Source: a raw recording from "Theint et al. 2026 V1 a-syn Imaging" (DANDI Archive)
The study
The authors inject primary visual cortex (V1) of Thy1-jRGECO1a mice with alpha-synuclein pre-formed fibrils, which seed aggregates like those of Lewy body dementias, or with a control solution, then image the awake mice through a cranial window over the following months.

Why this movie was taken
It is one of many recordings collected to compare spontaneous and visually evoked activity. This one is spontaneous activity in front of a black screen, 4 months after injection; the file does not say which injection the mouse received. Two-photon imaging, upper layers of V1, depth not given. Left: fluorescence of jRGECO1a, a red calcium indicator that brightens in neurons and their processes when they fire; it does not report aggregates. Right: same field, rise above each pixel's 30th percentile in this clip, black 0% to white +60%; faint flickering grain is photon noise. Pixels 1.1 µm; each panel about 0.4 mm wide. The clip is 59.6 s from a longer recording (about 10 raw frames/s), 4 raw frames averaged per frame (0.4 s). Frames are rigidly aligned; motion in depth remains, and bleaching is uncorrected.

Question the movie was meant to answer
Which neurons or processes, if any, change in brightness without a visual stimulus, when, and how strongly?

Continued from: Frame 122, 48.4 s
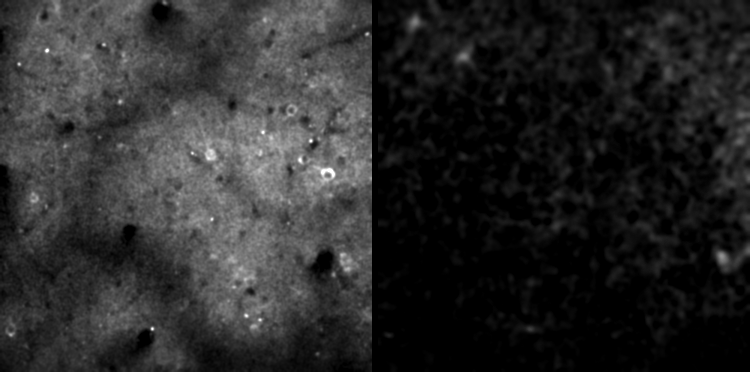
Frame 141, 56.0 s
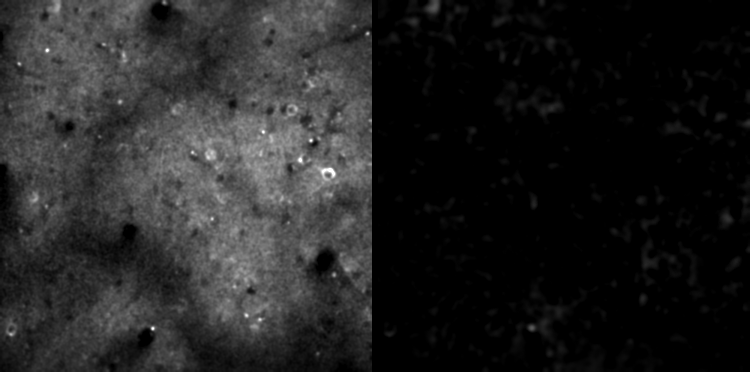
The quiet gives way to a few seconds of staggered firing against a weak, broad neuropil rise, then the network returns to its floor. At 50.0 to 50.4 s a structure in the upper left corner rises strongly. The cell above centre and a small cell just below the central ring cell rise modestly at 50.8 s, the first peaking at 51.2 s. By 52.0 s the left-edge cell is at the display limit and an upper-edge structure is near it. So is a soma toward the upper left, beside a small vessel, with a straight dendrite rising from it, as in a pyramidal neuron.

That soma and its dendrite dim at 52.4 s and brighten again together at 52.8 s, which suggests two bursts of spikes reaching the dendrite. By 53.6 s the dendrite is at baseline while the soma still glows moderately, as expected if thin processes clear calcium faster. Another upper-right ring cell, beyond the one that fired at 40.4 s, now fires strongly from 53.2 to 54.4 s. Its ring was in view at 50.8 s with little rise, and remains at 54.8 s as the rise ends, so true influx is likely.

The soma beside the lower-right vessel rises at 52.4 to 52.8 s and its lower edge at 54.8 s, and is quiet at 56.0 s. Several rings stay visible then, so falling activity explains the final quiet better than focus alone.

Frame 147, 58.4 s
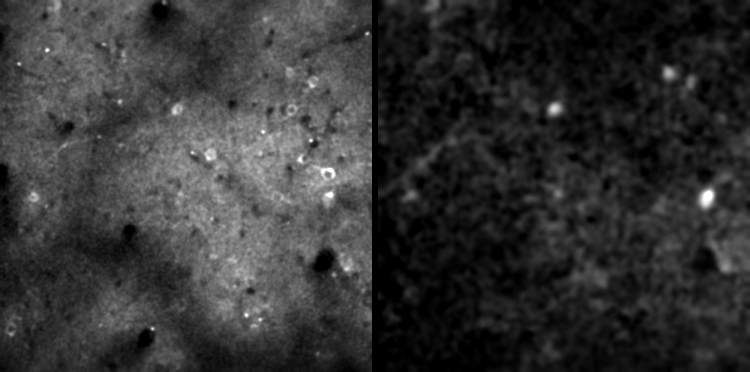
After about a second and a half of quiet, two neurons fire in quick succession as the surrounding neuropil rises. The cell above centre brightens strongly at 57.6 s beside a curved process, peaks at 58.0 s, and is fading by 58.4 s. The compact structure below the bright ring cell starts weaker but reaches the display limit at 58.0 s, with fine arms radiating from it. Those arms suggest it is a small soma with dendrites, settling the earlier choice between soma and process. The arms weaken by 58.4 s while the body stays bright, as expected if thin dendrites clear calcium faster.

The neuropil rise broadens over these frames and is strongest beside the lower-right vessel, so shared or arousal-linked input is plausible. The small upper-right cell that fired at 47.6 s rises moderately again at 58.0 to 58.4 s, and a long process toward the left edge appears weakly at 58.4 s. The tissue's resting pattern changes no more than usual, so these are probably real rises, though a small depth shift is not excluded.

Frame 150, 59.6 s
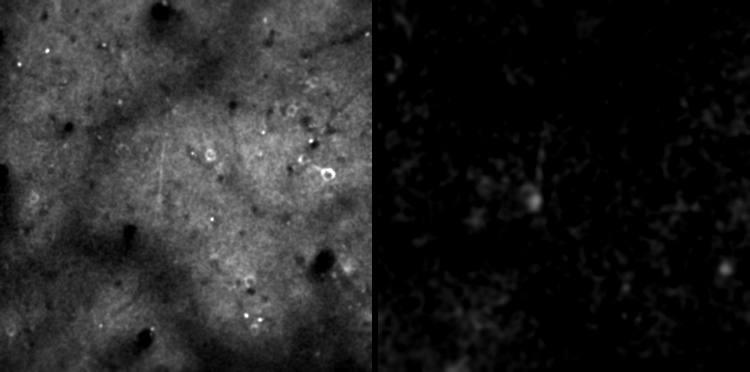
The last neuropil rise of the clip peaks at 58.8 s and fades within a second, with one soma firing and clearing as the recurring dendrite comes back. The soma beside the lower-right vessel climbs to near the display limit at 58.8 s, falls to a weak rise with a moderate spot at its lower edge at 59.2 s, and is near baseline at 59.6 s, fitting calcium influx and clearance. The left-edge cell rises to about +40% at 58.8 s for about a frame. The compact soma below the bright ring cell roughly halves with each frame after 58.4 s, and the cell above centre fades alongside it, as expected when firing has stopped and pumps remove the calcium.

The straight dendrite left of centre appears at 58.8 s, is strongest at its swelling at 59.2 s, and by 59.6 s keeps a weak signal there but little along the shaft. Faster clearance from the thin shaft could explain that. However, the tissue's resting pattern turns back toward the plane of the dendrite's first appearance as it returns, and changes abruptly at 59.6 s, so motion in depth probably contributes to both its arrival and its fade. The dendrite's repeated returns therefore remain weak evidence of repeated firing.

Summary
Neurons in awake V1 fire sparsely without a visual stimulus. Spikes and synaptic input admit calcium, jRGECO1a brightens, and pumps and buffers then restore the baseline. Quiet periods, as at 0.0 and 30.0 s, alternate with brief activity in single cells or small groups and weaker rises across the neuropil. A lower-centre soma bursts at 0.8 to 2.4 s and again at 32.0 to 32.8 s. One cell above centre fires repeatedly, strongly at 2.8 to 4.0, 20.8 to 21.2, 40.4, 42.0 and 57.6 to 58.4 s. It rises with an upper-right ring cell at 20.8 and 40.4 s, and at 20.8 s a third cell joins them. The left-edge cell peaks near 7.2, 38.0 and 52.0 s. The central ring cell and its dendrite rise most clearly at 46.4 to 47.2 s, and the cell is nearly clear by 48.0 s. An upper-left soma with its dendrite rises twice at 52.0 to 52.8 s, and a second upper-right ring cell at 53.2 to 54.4 s. Broad neuropil rises, including those at 1.6, 31.6 to 32.0, 47.6 and 58.8 s, probably reflect shared or arousal-linked input, with some motion in depth. At 59.6 s most of the network is near baseline, with weak signal left in the recurring dendrite.

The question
The movie answers it partly. About a dozen somata change without a stimulus, usually for one to two seconds. Several exceed +60%: the fluorescence itself gives roughly +140% for the lower-centre soma and at least +80 to 95% for the strongest others. The central ring cell (46.4 to 48.0 s) is a clear case, because the plane was steady. Good support also comes from the cell above centre, which rises repeatedly from a quiet baseline, the cells at 20.8 to 21.6 s, the upper-right cells (40.4 and 53.6 s), the upper-left soma (52.0 to 53.6 s) and the soma beside the lower-right vessel (47.6 and 58.8 s). Neuropil rises are broader and much weaker, about 11% at most. Processes are less certain. Those at 7.2 s fade together by 7.6 s with the plane steady, so shared input is likely. The straight dendrite tends to return when the tissue's resting pattern shifts, and at 14.0, 27.6 and 59.2 s it resembles the pattern at the dendrite's first appearance, so its repeats may be focus. One mouse with an unknown injection cannot show an effect of alpha-synuclein.

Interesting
1. Dendrites seem to lose calcium before their somata: in the central cell at 47.6 s, the upper-left soma at 53.6 s and, less clearly, the compact cell at 58.4 s. Their high surface-to-volume ratio could explain this. I am moderately sure, because the plane was steady in the first two, but thin processes are dim. Fast volumetric imaging with a calcium-insensitive marker would test it.

2. The right-hand ring cell is exceptionally bright at rest throughout, yet rises strongly only once, at 6.4 s, and otherwise modestly. It may express more indicator, hold high resting calcium or be stressed. I am sure of the brightness but not the cause; saturation of the indicator could mask transients. Lifetime imaging with a calibrated, lifetime-sensitive calcium sensor, then histology for stress markers and phosphorylated alpha-synuclein, could separate these.

3. Depth motion is real here, but broad neuropil rises do not track it: the largest steps, at 5.2, 1.6 and 47.6 s, come with no consistent change in the tissue's fine resting pattern, and across the clip the two are unrelated. Movement-related arousal could still drive the rises. My confidence in a neural contribution is moderate. Pupil and locomotion tracking with a structural reference channel would test it.

